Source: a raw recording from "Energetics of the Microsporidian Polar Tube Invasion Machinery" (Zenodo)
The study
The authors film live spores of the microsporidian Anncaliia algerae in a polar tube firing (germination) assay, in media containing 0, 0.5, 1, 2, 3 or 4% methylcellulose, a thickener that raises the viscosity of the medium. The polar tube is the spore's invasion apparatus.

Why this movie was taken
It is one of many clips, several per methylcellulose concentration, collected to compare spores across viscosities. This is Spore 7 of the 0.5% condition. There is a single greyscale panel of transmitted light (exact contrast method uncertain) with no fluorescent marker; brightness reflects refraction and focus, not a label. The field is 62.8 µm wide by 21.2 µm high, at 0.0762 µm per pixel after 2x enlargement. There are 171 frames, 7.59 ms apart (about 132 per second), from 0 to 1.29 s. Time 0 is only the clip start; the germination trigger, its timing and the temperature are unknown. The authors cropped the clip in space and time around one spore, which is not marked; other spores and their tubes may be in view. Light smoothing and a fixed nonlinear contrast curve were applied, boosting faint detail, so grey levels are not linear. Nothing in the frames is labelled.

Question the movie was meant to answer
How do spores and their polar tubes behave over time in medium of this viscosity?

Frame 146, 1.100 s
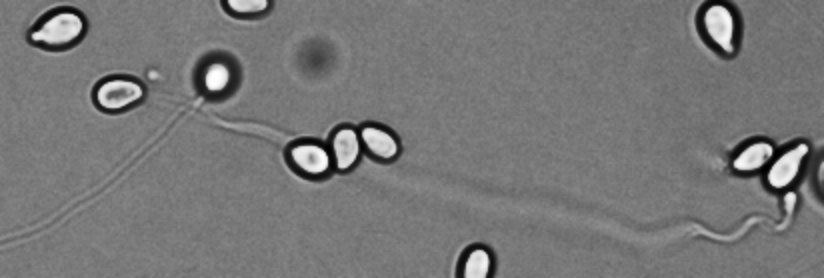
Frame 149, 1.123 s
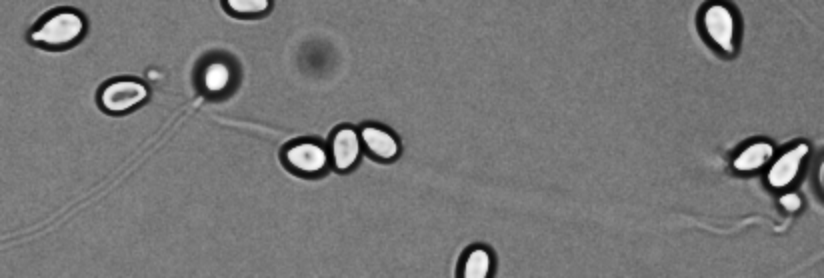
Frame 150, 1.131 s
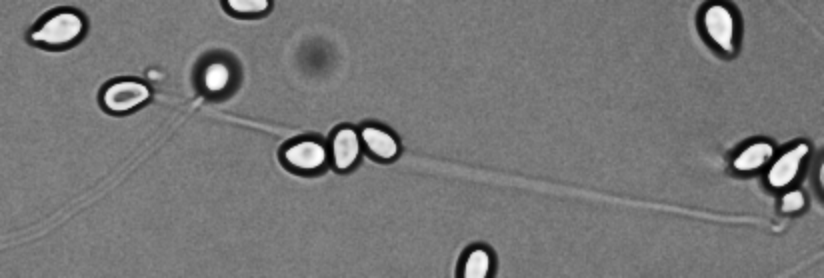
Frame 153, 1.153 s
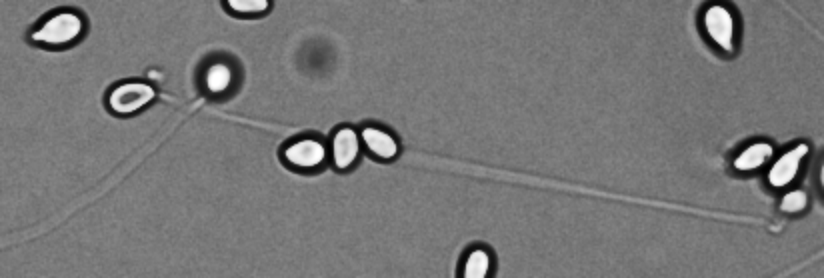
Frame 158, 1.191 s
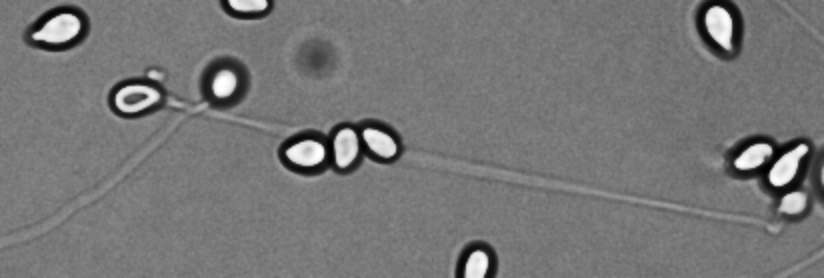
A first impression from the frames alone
The whole tube pulls taut within about one frame as the tip body forms. Between 1.123 and 1.131 s a wavy, partly defocused tube becomes nearly straight from the cluster to the hook, while its tip end barely moves and its spore moves toward it. Slack vanishes although the ends approach, so contour is lost or hidden slack is drawn in. The speed suggests an abrupt mechanical switch, perhaps loss of lumen pressure or cargo that had kept the wall extended, and not slow relaxation. Shortening after sporoplasm release is reported elsewhere (PMC10931468); the single-frame timing here is the notable part.

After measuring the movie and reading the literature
Polar tube tightens as the parasite body exits
In the one filmed spore studied closely, the wavy invasion tube straightened and its ends drew together as the parasite's contents emerged at the far end, pulling the empty spore along until it came loose; similar pulling was seen in the three other movies where contents emerged.

A microsporidian spore fires a long thin tube, then sends its contents through it. What cannot be tested here comes first: these are single focal planes without a tube label, so three-dimensional length, wall diameter and pressure are unknown, and the cause stays inferred.

The observation holds. As the parasite body emerges, deviation of the distal tube from a straight line falls from 0.53 um (frame 138) to 0.32 (148) and 0.055 (150); the near-spore segment straightens in the same frame. The spore creeps 1.3 um toward the nearly fixed hook over frames 146-158, then jumps about 3.5 um in frame 159, visibly streaked. I read the jump as lost adhesion. Background spores and an older neighbouring tube do not follow.

Spore pull occurs in 4 of 4 movies with body exit and 0 of 2 without, where spores moved at most 0.12 um. Straightening was measured in 2 of 3 traced tubes: Spore-12's middle kept its shape, and untraced Spore-3 stayed zigzag at its far end. The one-frame collapse and the jerk are each 1 of 4. Even here flattening begins near frame 140 and spore motion lasts a dozen frames. Gradual shortening that runs out of slack fits as well as an abrupt switch.

Tube contrast falls in 2 of 2 movies with stable focus, confirmed by constant bystanders, suggesting emptying or thinning. It does not fall in the main movie, where focus drifts. Spore-12's loss is uneven, mostly near the spore, so withdrawal into the spore or sliding remains open beside wall contraction.

Could projection do it? Out-of-plane slack before the event makes the starting tube longer, so the first reader's refutation works the other way. Hiding constant length would need a deep bow afterwards, yet the tube looks sharper. Projection does mean that contour loss cannot be stated exactly. Contrast processing and cropping change grey levels, not positions; frame 149 is blurred.

The source paper's text does not mention this. The biology is in print: PMC7526891 states that waveform amplitude is reduced as cargo emerges, crediting Frixione 1992, which I could not open, and that tubes shorten afterwards, 3% in A. algerae. PMC10931468 suggests the wall stretches around cargo and contracts after.

What remains is modest: finer timing, spore pull as a sign of tension, and one jerk with roughly 11% end-to-end loss (anchors by eye).

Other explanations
1. Tube drawn back into the spore, or sliding (about 20%). Not excluded; Spore-12's uneven loss near the spore favours it. Against: in E. hellem shortening is distributed along the tube rather than retraction into the coat (PMC7526891), another species.
2. Constant contour with out-of-plane slack (about 5%). A bow before the event makes the starting tube longer, so it cannot balance the books. A bow about 6.6 um deep afterwards would be needed to hide 2.5 um over 46 um, yet the tube is sharper after (focus also drifted). The first reader's refutation test points the wrong way.
3. The expanding sporoplasm pulls on the tube (contributor, about 15%, not exclusive). The hook does not move outward, and spores are also pulled in Spore-12 and Spore-3, where the tip body is not braced on other spores.
4. Focus, drift or splice (under 2%): background spores and the neighbour tube do not follow.
5. Flow or collision (under 3%): in the main movie bystander spores off the tube do not move, and in Spore-3 the bystander moves the opposite way.

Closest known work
PMC7526891 (opened), nearest: live imaging including A. algerae. Says waveform amplitude is reduced as cargo emerges, 'as has been previously noted' (Frixione et al. 1992), and that tubes shorten after ejection: E. hellem 24%, A. algerae 3%, E. intestinalis 5% at 3 s. Its S6 Video legend says segments contract at slightly different times. Same: flattening, shortening, timing with exit, species. Different: 14-50 frames/s; no spore pull or jerk in the passages read; smaller A. algerae shortening.
Frixione et al. 1992: not opened; known only through that citation.
PMC10931468 (opened): V. necatrix tube shortens after emergence; cryo-ET suggests the wall stretches around cargo and contracts after. Different species, 15 frames/s.
PMC10468886 (opened): review repeating rapid shortening after release.
PMC10381864 (opened): notes PTP1 elasticity.
Left as new: finer timing, spore pull, and one jerk.

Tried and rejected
First spore segmentation failed on threshold, redone. Full-width tube trace derailed at the left edge in frames 152-162, so the span was cut to x 470-745. The three-spore cluster centroid was discarded because segmentation split it. Spore template tracking after frame 161 is unreliable (overlap). Fixed-template tracking in Spore-6 and 1% Spore-2 failed with focus and was replaced by frame-to-frame tracking. Spore-6 contour traces were unstable and not used.

